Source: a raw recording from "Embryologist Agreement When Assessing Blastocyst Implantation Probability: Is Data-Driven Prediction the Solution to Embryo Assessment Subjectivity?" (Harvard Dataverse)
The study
Embryologists and a data-driven model graded embryo videos for implantation probability, and three embryologists also gave morphology scores. This embryo's grades and outcome are not given. There are no treatment or control groups.

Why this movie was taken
It is one recording of many, made to follow a single living human embryo in culture and used as material for grading; it was not chosen for a particular event. One embryo sits in a round microwell of a time-lapse incubator (EmbryoScope-type, inferred). Grey is label-free transmitted light at one focal plane; the large ring is the well wall. There are 472 frames, about 15 min apart, from 0.6 to 118.7 h on the instrument's clock (zero not stated; inferred insemination). Frame 100 = 25.4 h, 200 = 50.4 h, 300 = 75.4 h, 400 = 100.7 h. No stimulus or treatment is recorded; insemination method and culture conditions are unknown. Pixel size is not recorded. Made from compressed video, shrunk to 360 px, corner labels blanked, fixed contrast, no registration; abrupt whole-field shifts in position, focus or brightness are probably instrumental or from dish handling.

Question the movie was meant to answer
How does this embryo's appearance change over the recording, and when, as a basis for judging its implantation probability?

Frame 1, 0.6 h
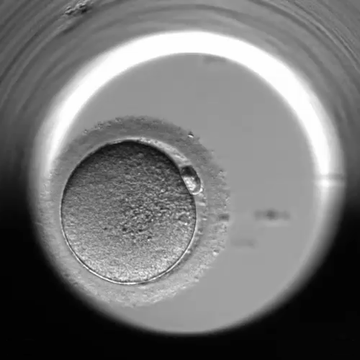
The system is a single human egg at the very start of development, still one large cell with no pronuclei visible. Its granular cytoplasm holds the maternal mRNA, proteins and mitochondria that, as known from other human embryos, drive the first cleavages until the embryonic genome takes over at around the four- to eight-cell stage. The zona pellucida, a thick glycoprotein coat, encloses the egg and will later hold the blastomeres together. A polar body lies in the narrow perivitelline space, so the egg has completed meiosis I. It is probably the first polar body, since the second usually leaves a few hours after sperm entry, and fertilization cannot yet be confirmed. The zona carries almost no cumulus cells; being stripped this early hints at ICSI, though the method is not recorded.

The cytoplasm is coarser in one patch toward the polar body side, probably clustered organelles, and the cell surface is smooth and unbroken, so the egg looks intact.

If fertilized, it should complete meiosis II, form two pronuclei, cleave, compact and build a fluid-filled blastocyst by about day five. The recording follows whether and when this embryo reaches each step, the evidence graders use to judge implantation probability.

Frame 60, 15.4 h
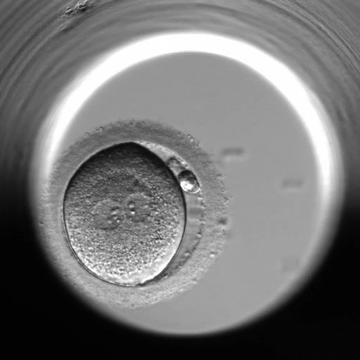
The egg has become a normally fertilized zygote: two pronuclei now lie side by side near its centre, most likely one maternal and one paternal. A second small body emerges beside the first polar body by about 3 h and is distinct by 8 h, so the egg has probably finished meiosis II, which supports the earlier reading of the first one. Faint pronuclei appear around 10 h, then enlarge and meet by 13 to 15 h. In other human zygotes, microtubules from the sperm centrosome and dynein bring them together. Their nucleolar precursor bodies now gather toward the shared border, where chromatin is known to cluster before mitosis.

The egg also shrinks from the zona, widening the perivitelline space, mostly in the first hours, as expected after activation and cortical granule release. By 13 h a smoother rim clears along part of the cortex, probably as mitochondria and other organelles move inward around the pronuclei. DNA replication is probably under way, but cannot be seen here.

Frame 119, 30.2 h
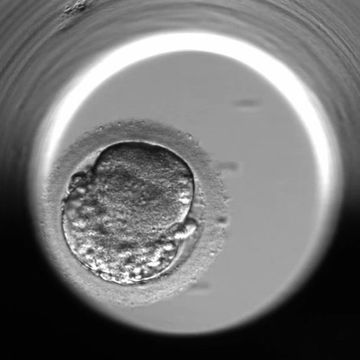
The zygote completes its first mitosis, but the new blastomeres then contort violently and shed cytoplasm as fragments. The pronuclei stay side by side until 22.2 h and are gone by 22.4 h as their envelopes break down; the cytoplasm turns more even and its clear cortical rim fades, probably as organelles redistribute when the spindle forms. At 24.7 h the cortex notches inward beside the polar bodies, and by 25.2 h a deep furrow, presumably closed by an actomyosin ring, separates two blastomeres of roughly similar size, with small fragments clustered at its ends.

From 25.7 h both blastomeres shrink from the zona, shift and pull into rounded lobes, so that up to four cell-like outlines appear by 26.1 to 26.4 h. By 26.9 h the lobes have merged again, leaving two overlapping cells. This was therefore probably a passing cortical contraction or failed extra furrow rather than a completed division, although a third cell cannot be excluded. In other human embryos, blastomeres that roll and then fragment after first cleavage ("twist-and-crumble") reach the blastocyst stage less often (PMC6521525).

By 30.2 h fragments or blebs crowd over the lower cell while the upper stays smoother. Such fragments can carry chromosomes; some are later reabsorbed. No clear interphase nuclei are visible, so chromosome segregation cannot be judged. Persistent fragmentation would count against the embryo in grading.

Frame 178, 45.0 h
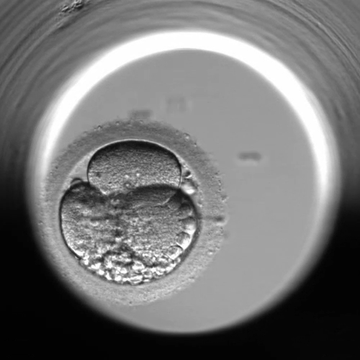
The embryo goes through its second round of cleavage, splitting into at least three large blastomeres. Through 35.4 h it stays in a long interphase, with two smooth cell outlines crossing in a lens-shaped overlap; this makes the third cell suspected at 30.2 h less likely. One blastomere then rounds up and broadens by 36.4 to 36.7 h, as cells do on entering mitosis, and by 37.2 to 37.4 h furrows separate an upper cell from two lower ones lying side by side. The roughly 12 h since first cleavage fits the usual human second cell cycle and argues against an abnormally rapid direct cleavage. A fourth blastomere may lie out of focus, or one daughter may still be undivided.

By 40 h the upper cell has rounded into a smooth oval, and the arrangement then barely changes, so the blastomeres are probably back in interphase, replicating DNA. No nuclei can be made out clearly.

The fragments now form a cap beneath the lower cells, probably displaced as the blastomeres divided. Small fragments or blebs are also distinct along the right-hand lower cell's outer edge by 45 h, so fragmentation persists.

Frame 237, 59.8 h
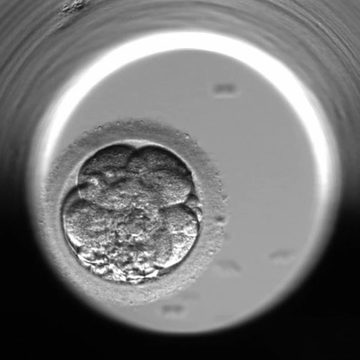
The embryo goes through its third round of cleavage, in a burst followed by a pause. The blastomeres hold still through 48.7 h. By 49.0 h a furrow cuts the upper cell into two rounded halves, and a second outline appears in the lower left cell, which may be dividing too or revealing the hidden fourth blastomere. The large right-hand lower cell stays whole until 50.0 h, loses its outline at 50.2 h and has been replaced by smaller ones by 50.5 h. This leaves at least six overlapping cells and possibly eight. The roughly 12 h since the previous round fits a normal human cell cycle, and a stagger of about an hour and a half between cells is common.

From about 52 h the cells only settle against one another, probably in interphase. In other human embryos, major embryonic genome activation occurs around this stage, and many arrest here if it fails. Cell outlines remain scalloped, so compaction has not begun.

The row of blebs along the right-hand lower edge vanishes as that cell divides, either reabsorbed or displaced, but a few bodies stay in the cleft at the right-hand edge and the fragment cap persists.

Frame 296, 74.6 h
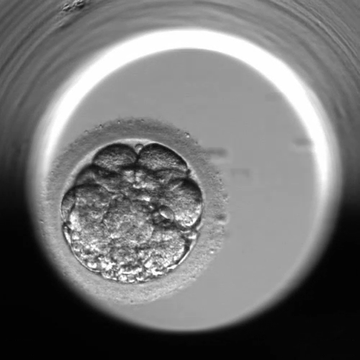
The embryo enters its fourth round of cleavage, which argues against arrest at the eight-cell stage and suggests that genome activation has been sufficient to continue. The blastomeres hold nearly still through about 66 h, probably in interphase. The round starts on the left, where the large lower cell gives way to smaller outlines between 66.3 and 66.8 h. By 67.3 h, the broad upper right cell has given way to two rounded, separate cells, opening a gap beneath the zona. Smaller outlines keep appearing and shifting through 74.6 h, including a second rounded cell at the top from 74.1 h, so the cells probably divide out of step. At least eight outlines now overlap, with more likely hidden. The roughly 16 to 17 h since the last round is plausible for a human cell cycle.

Deep clefts still separate the cells, so E-cadherin adhesion and cortical tension have not yet compacted the embryo; mitotic rounding may temporarily oppose that step.

New small round fragments or blebs appear near the upper cells by 69.6 to 72.1 h, and the lower cap persists.

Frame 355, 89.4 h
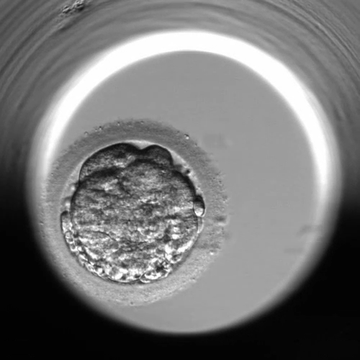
The embryo compacts into a morula, but incompletely. Through 84.3 h the clefts between central blastomeres soften gradually while outer cells still bulge. At 86.9 h rounded cells stand out again at the lower right, probably from mitotic rounding or a brief loosening. By 89.4 h most cells share one smooth, continuous outline and their borders are hard to trace, so the decisive step takes only a few hours. In other human embryos, actomyosin tension at the outer cortex drives this, with E-cadherin holding the contacts; polarity and tight junctions then prepare outer cells to become trophectoderm.

Two upper cells still bulge outside the mass. The right one shows a much smaller dome by 89.4 h and may be partly drawn in or overlapped by its neighbours. Excluded cells are sometimes chromosomally abnormal, but that cannot be judged here.

The fragments now line the gap between morula and zona below and at both sides, so compaction leaves much of this debris outside. No blastocoel is visible yet.

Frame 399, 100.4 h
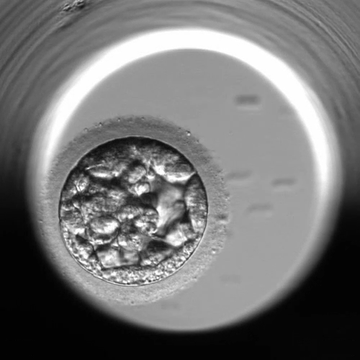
The embryo begins to cavitate, turning from morula into early blastocyst. Through 94.9 h it remains solid, though several upper cells bulge again from 91 h as a cap set off from the mass by notches. That cap stays distinct until about 97 h and only then flattens into the smooth outer contour. Internal clefts appear by 96.6 h, distinct spaces open between outer and inner cells by 98.1 to 98.6 h, and by 100.4 h a larger cavity lies on the right with smaller pockets below. In other mammalian embryos, Na⁺/K⁺-ATPase drives ions and water inward, tight junctions seal the outer layer, and pressurized fluid pries contacts apart before pockets merge; the same probably happens here.

The embryo now fills the zona with a smooth outline, so the outer cells are probably forming a working trophectoderm. The upper cells that seemed excluded at 89.4 h now appear to join this outer layer, so their exclusion was apparently temporary. The fragments are pressed into a crescent against the lower zona, outside the cavity. The rounded cells beside the cavity may include the future inner cell mass, but no compact cluster is identifiable yet.

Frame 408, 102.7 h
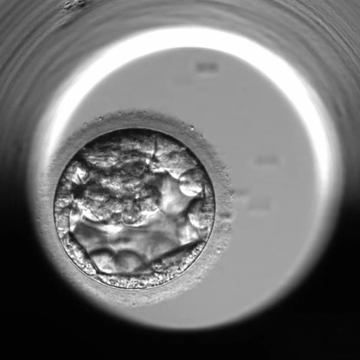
The embryo rapidly expands its blastocoel as the separate fluid pockets join. A space opens beneath the inner cells by 100.9 h and widens through 101.9 h; by 102.4 h it appears continuous with the right-hand cavity, apart from what one focal plane may hide. The likely sequence is ion-driven water entry, contacts breaking under pressure, then small pockets draining into larger ones.

The embryo's diameter grows by nearly a tenth and the zona thins visibly, so the trophectoderm seal is probably holding pressure. Outer cells now line the cavity, some still domed inward, and one rounds up at the right wall by 102.7 h, perhaps entering mitosis. This layer is not yet a thin, flat epithelium.

The inner cells gather into a broad cluster on the upper side, a candidate inner cell mass, though overlapping trophectoderm could contribute. The fragment crescent narrows against the lower zona, still outside the cavity.

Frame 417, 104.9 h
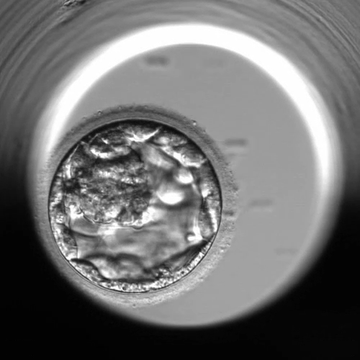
The blastocoel keeps expanding, and its fluid now separates the inner cells from the trophectoderm on one side. The embryo widens steadily by about 7%, roughly a fifth in volume if spherical, while the zona thins further, so ion-driven water entry probably still outpaces leakage. From 103.4 to 103.9 h, a space opens between the upper right wall and the cell cluster. The cluster is left as a more distinct mass anchored at the upper left, a stronger candidate inner cell mass; part of the broader cluster noted earlier was probably overlapping trophectoderm.

Outer cells also appear to divide as they stretch. A large, smooth, rounded cell stands out at the lower left wall at 103.9 h, and two smaller outlines replace it by 104.2 h, consistent with mitosis. The rounded cells at the right and upper right flatten too, though their division is less clear. More cells would help cover the growing surface. The fragment crescent is squeezed thinner, especially at the lower left.

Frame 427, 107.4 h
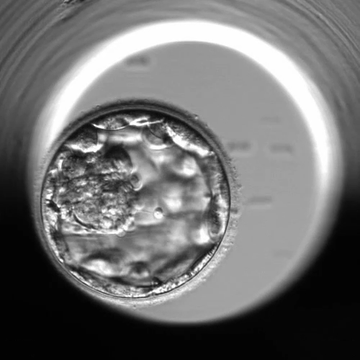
The blastocyst keeps inflating, and its fluid now peels the inner cell mass away from the upper trophectoderm. The embryo widens steadily by about 9%, nearly 30% in volume if spherical, with no collapse visible, so the trophectoderm still holds pressure while the zona thins further. Between 105.7 and 106.7 h a gap opens above the cluster, leaving domed cells on the upper wall and a more compact mass anchored to the left wall. This strengthens its identity as inner cell mass and moves the attachment lower than noted at 104.9 h.

A smooth, rounded cell or large bleb stands out on the mass's upper edge from 106.2 h, perhaps entering mitosis or only loosely attached. A small vesicle-like body protrudes beside it by 106.9 h. At 107.4 h a thin thread joins the mass to a round body in the cavity, probably a cytoplasmic string carrying a vesicle; a blurred body, perhaps the same one, lay farther out in the cavity at 107.2 h. In other human blastocysts, such strings link inner cells to the trophectoderm of the far wall (PMC10366360). Lower wall cells flatten, and the fragment crescent thins.

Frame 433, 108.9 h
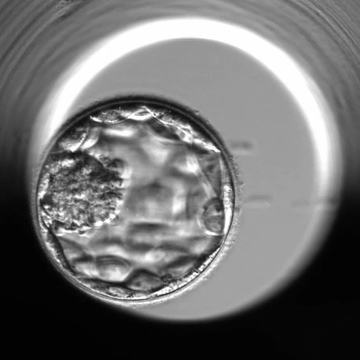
The blastocyst keeps inflating while its inner cell mass consolidates into a rounder, tighter clump against the left wall. The embryo widens by another 4 to 5%, roughly 14% in volume if spherical, with no collapse, so fluid pumping still outpaces leakage. The inner cells probably tighten through their own adhesion and cortical tension as the cavity grows.

The round body seen in the cavity at 107.4 h travels inward in steps, reaches the edge of the mass by 107.9 h and can no longer be made out after 108.2 h. This fits a vesicle carried back along a cytoplasmic string: in other human blastocysts, vesicle-like bodies move along such strings from the trophectoderm to the inner cell mass as well as outward (PMC10366360). A retracting loose thread would look similar, and its outer end is never in view here. The smooth cell on the mass's upper edge also settles into its outline without a clear division, so mitosis there is unsupported.

At the right wall, a trophectoderm cell rounds up by 108.7 h beside a straight, taut boundary lying slightly inside the zona. It may be preparing to divide, or the layer may be pulling inward locally.

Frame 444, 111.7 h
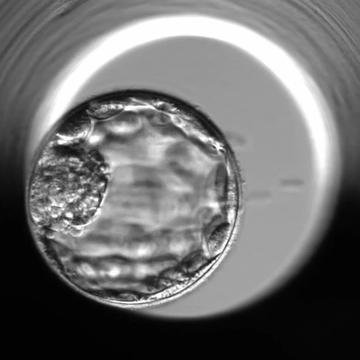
The blastocyst keeps inflating while its inner cell mass flattens against the left wall and smooths its cavity-facing surface. The embryo widens by another 7%, a little over a fifth in volume if spherical, with no collapse, so the trophectoderm seal still holds and the zona stretches thinner.

The inner cells bulge as separate knobs until 109.9 h, including one on the upper edge. From 110.4 h those outlines merge into a continuous curve, and the mass becomes shallower and taller. Stronger cell contacts and surface tension probably draw the knobs in, while the expanding wall may stretch the mass's base. Hypoblast formation cannot be inferred without markers. Small blebs persist at its lower corner.

At the right wall, the taut boundary relaxes toward the zona by 109.4 to 109.9 h, so the inward pull was local and brief. Two lens-shaped cells then lie along this wall; the rounded cell may have divided, but no furrow is visible and its neighbour may already have been there.

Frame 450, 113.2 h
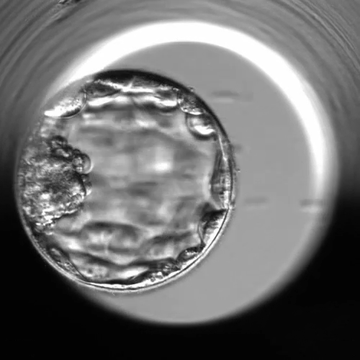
The inner cell mass loses the smooth surface it had just gained and begins to bleb into the cavity. By 111.9 h small round bodies bud from its upper edge and middle. By 112.4 h the upper ones form a cluster with one large, clear, smooth vesicle, and a smaller one sits below. They persist at 113.2 h, so the smoothing noted at 111.7 h was temporary. Cortical blebbing where cells lack neighbours is one explanation. Shedding of dying cells is another; apoptosis is common in human blastocyst inner cell masses, but no marker shows it here.

At the upper right wall, a trophectoderm cell thickens into a smooth lens by 112.4 h. By 112.9 h a rounded, domed cell lies beside a flatter neighbour, consistent with division, though no furrow is visible.

The blastocyst widens by only about 2%, slower than before, without collapse. The seal holds, but fluid entry and leakage may be nearer balance, or the zona resists more. It also shifts within the well by 113.2 h, so some changes there may reflect a new focal plane.

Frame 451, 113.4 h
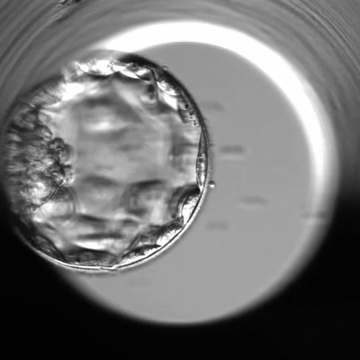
The blastocyst stays inflated and shows no clear developmental step in these 15 minutes. Its height is essentially unchanged and no collapse is visible, so the trophectoderm seal still holds, and the slower growth noted at 113.2 h continues. The whole embryo shifts further toward the side of the well, more likely from a jolt or rolling than from its own activity. The well edge now distorts the inner cell mass side, so its coarser, streaked look is not evidence of cell change.

The small bodies on the mass's cavity-facing edge persist, but the large clear vesicle is harder to make out; it may have shrunk, been drawn in or left the focal plane. Along the upper right wall, the smooth domed cell is replaced by a flatter, granular outline with a row of dark dots. It could be respreading after the suspected division, but tilt could reveal a different cell, so that division remains unconfirmed. The lens-shaped cell below persists and looks thinner. No zona breach is visible, so hatching cannot be claimed.

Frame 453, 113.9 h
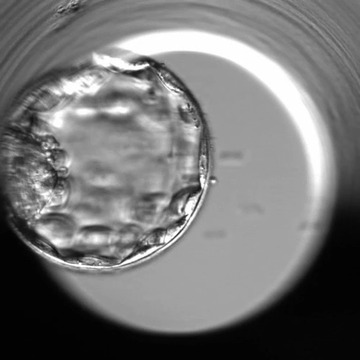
The blastocyst stays inflated without a clear new developmental step, so its trophectoderm seal still holds and fluid entry probably roughly balances leakage. Its size is essentially unchanged, extending the slowdown seen since 113.2 h. It continues to shift, and probably roll slightly, against the well wall, so different cells come into focus.

The inner cell mass keeps its knobbly cavity-facing edge, where small clear vesicles stand out again by 113.9 h. Their recurrence favours persistent blebs or loosely held cells over a brief event, but cannot tell live blebbing from dying cells.

Along the floor, smooth trophectoderm domes become distinct beside the mass, more likely through the new tilt than sudden rounding. At the upper right wall, the flat outline noted at 113.4 h now resolves into a thin lens and a separate dotted body. These may be two neighbouring cells, so respreading of one divided cell is less secure. No zona breach is visible.

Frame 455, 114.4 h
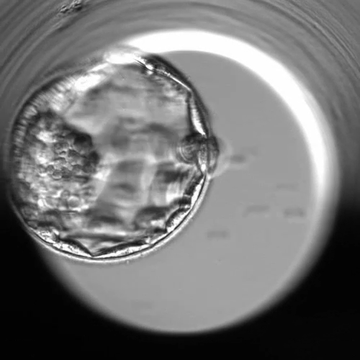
The blastocyst has probably begun to hatch: trophectoderm appears to herniate through a small gap in the zona. At 114.2 h the wall opposite the inner cell mass shows no such bulge. By 114.4 h a rounded body inside the wall lies against a second one outside it, with a faint clear bleb beyond, as if cytoplasm were squeezed through a narrow neck. In other human blastocysts, fluid pressure, trophectoderm contraction and possibly proteases open the zona. The embryo also rolls abruptly, however, so an older opening, natural or made by handling, may simply have turned into view.

The cavity stays open, so there is no major collapse. The nearby trophectoderm runs in straight facets slightly inside the zona, perhaps from local tension or a small pressure loss.

The inner cell mass now presents a broad cobblestone of small rounded units, probably through the new tilt. Some "vesicles" noted earlier may therefore be whole cells rather than blebs.

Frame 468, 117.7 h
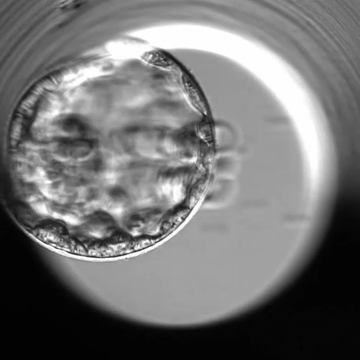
The blastocyst continues to herniate through the zona, so hatching now looks active, although it remains at an early stage. The paired body straddling the wall persists at 114.9 h and loses its sharp outline by 115.4 to 115.9 h. A faint dome or lobe stays outside the same region throughout, a second is visible by about 116.2 to 116.4 h, and three lie in a row by 117.7 h. They are probably trophectoderm cells or blebs pushed out by cavity pressure. They lie out of focus, so their number and the gap's width are uncertain, and an older opening is still not excluded.

The rest of the embryo stays expanded, perhaps slightly larger. From 115.7 h blurred rounded shapes line up inside the cavity between the exit and the inner cell mass; they lie outside the focal plane and could be cells within the cavity or on its near or far wall. The straight facets relax against the zona by about 115.9 h, so the tension or pressure loss suspected at 114.4 h was brief. An upper right cell domes inward at 114.9 to 115.4 h, then flattens without a visible furrow. Floor cells become thicker and more scalloped.

The inner cell mass loses its cobblestone look from 115.4 h, probably through a focus or tilt change, so its compaction cannot be judged.

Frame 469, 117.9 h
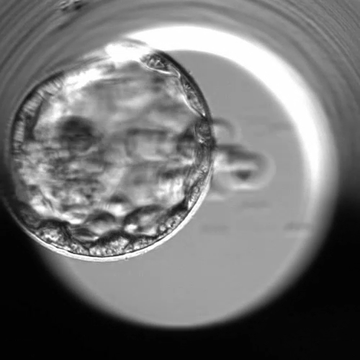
The blastocyst pushes more material out through the zona, which strengthens the case for active hatching. At 117.7 h three short lobes lay in a row outside the wall. By 117.9 h the middle one has lengthened into a rounded finger reaching roughly twice as far, while its neighbours look fainter and may have been drawn in, overlapped or lost from focus. The lens-shaped trophectoderm cells at the upper right wall barely move, so rolling alone is unlikely to explain the extension. Such a fast advance suggests cavity pressure driving a trophectoderm cell or fluid-filled bleb through a narrow gap, though the neck remains out of focus and the gap's origin unresolved.

The cavity stays open without collapse. Two floor cells now dome more distinctly inward, perhaps because wall tension eases slightly as material escapes, although a small focus change could do the same. The clear vesicle outline at the inner cell mass's upper edge blurs into a dark rounded body, which is probably focus too.

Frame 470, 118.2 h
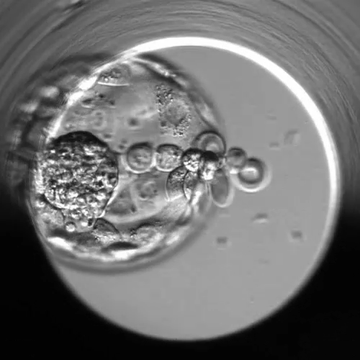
The blastocyst takes no clear new step in these 15 minutes, but the focal plane jumps to another depth and shows what is leaving the zona. The "finger" of 117.9 h resolves into separate rounded bodies, two in a row outside with an oval one beside them, so it was probably a string of cells or blebs rather than one lengthening process, and its rapid advance is less secure. Dark, granular bodies crowd the exit, consistent with squeezing through a narrow gap, though the gap's edges remain unclear.

Two more rounded cells line up between the exit and the inner cell mass, with a short strand joining the nearer one to the mass. They match the blurred shapes present since about 115.7 h, so they have come into focus rather than just formed. They could be loosely attached cells crossing the cavity or trophectoderm cells on the wall; the wall is the simpler reading, because flat trophectoderm cells appear face-on in the same plane, one with granules ringing a clear, probably nuclear area.

The inner cell mass is a compact, sharply bounded oval, so the cobblestone of 114.4 h did not mean lasting loosening. The cavity stays open.

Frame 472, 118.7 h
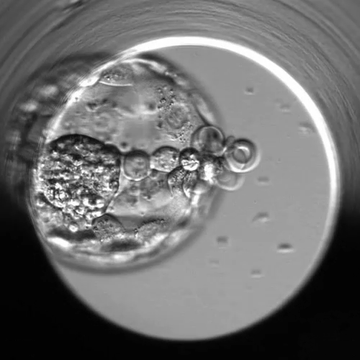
The blastocyst makes no clear net advance in hatching, but its herniated cells or blebs move as if tethered at a narrow neck. The outer pair swings upward by 118.4 h and overlaps closer to the wall by 118.7 h, while the oval body pivots outward and then looks shorter and rounder. The zona nearby barely moves, so whole-embryo rolling is an unlikely cause; passive swinging or changing pressure is more plausible. Inside the exit, one rounded body looks fuller by 118.7 h, perhaps swelling against the neck or coming into focus.

Of the chain of rounded cells, only the one nearest the inner cell mass moves clearly. It slides sideways by about a quarter of its width and slightly toward the mass, whose upper corner reaches out to meet it, while its neighbour and the granular body at the exit hold nearly still. The chain is therefore not pulled along as one strand. The closing contact supports local adhesion between this cell and the mass, but does not show whether the row crosses the cavity or lies on the trophectoderm wall, and the cells' identity remains unknown.

The recording ends with an open, expanded cavity, a compact inner cell mass and early herniation, but not complete hatching. Implantation cannot be inferred from these frames alone.

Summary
A human embryo first divides its egg cytoplasm, then builds a sealed epithelium that pumps fluid inward. Here two pronuclei appeared by about 10 h and vanished by 22.4 h, and two blastomeres with fragments were present by 25.2 h. Both then contorted into as many as four lobes at 26.1–26.4 h before merging back to two by 26.9 h. Further cleavage rounds came at about 37 h, 49–50.5 h and from 66 h; overlap makes exact cell counts uncertain. Continued division past eight cells suggests adequate embryonic genome activation. Most cells compacted by 89.4 h, leaving fragments outside.

Fluid spaces opened at 96.6–100.4 h and merged by 102.4 h. The blastocoel then expanded and the zona thinned without visible collapse, the embryo widening by nearly half between 100.4 and 112.9 h. This implies a tight trophectoderm; Na⁺/K⁺-ATPase and tight junctions probably did this, as known in other mammals. Inner cells gathered against one wall into a probable inner cell mass. Growth slowed around 113 h. From 114.4 h, cells or blebs lay outside the zona, consistent with early hatching, which was incomplete at 118.7 h.

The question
The movie answers the descriptive part clearly and the prognostic part only partly. Favourable evidence is two pronuclei (15.4 h), cleavage near usual human timing (25, 37, 49–50.5 h), compaction (89.4 h), an expanded cavity (107.4 h), and a compact inner cell mass with probable herniation (118.7 h). Unfavourable evidence is the contortion and fragmentation after first cleavage (25.7–30.2 h), a pattern linked elsewhere to fewer blastocysts but not to worse pregnancy rates once one forms (PMC6521525). Fragments persisting to 74.6 h and beyond, initially incomplete compaction, and blebs or loose cells near the inner cell mass (from 111.9 h) also count against it. Graders would probably score it as a well-developed blastocyst. Its implantation probability cannot be calculated: ploidy, maternal factors, grades and outcome are absent, and one focal plane hides cells. Rolling and refocusing after 113 h weaken late comparisons.

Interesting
First, rounded cells form a row from the inner cell mass toward the zona exit, blurred from about 115.7 h and sharp at 118.2–118.7 h. They could be adhesive inner cells, displaced trophectoderm, cells on the wall or dying cells being expelled. The nearest cell touches the inner cell mass, but a link across the cavity is unproven and identity is unknown. Confocal stacks with NANOG, GATA3, E-cadherin and cleaved caspase-3 staining would test this.

Second, the exit lies roughly opposite the inner cell mass, and no major collapse precedes it in the frames. Pressure may have opened a weak site there, or rolling may have revealed an older, possibly handling-made hole. Confidence is low. Handling records, multi-plane imaging and comparison with untouched embryos would help.

Third, compaction left much fragmented material outside, yet a blastocyst formed, and two initially excluded upper cells apparently joined the outer layer by 100.4 h. The embryo may discard debris while retaining usable cells; one heavily fragmented embryo that set its fragments aside led to a live birth (PMC6077517). Debris exclusion is fairly secure; rejoining is less so. Light-sheet lineage tracing, with sequencing of fragments and embryo, could show which cells and chromosomes were lost.

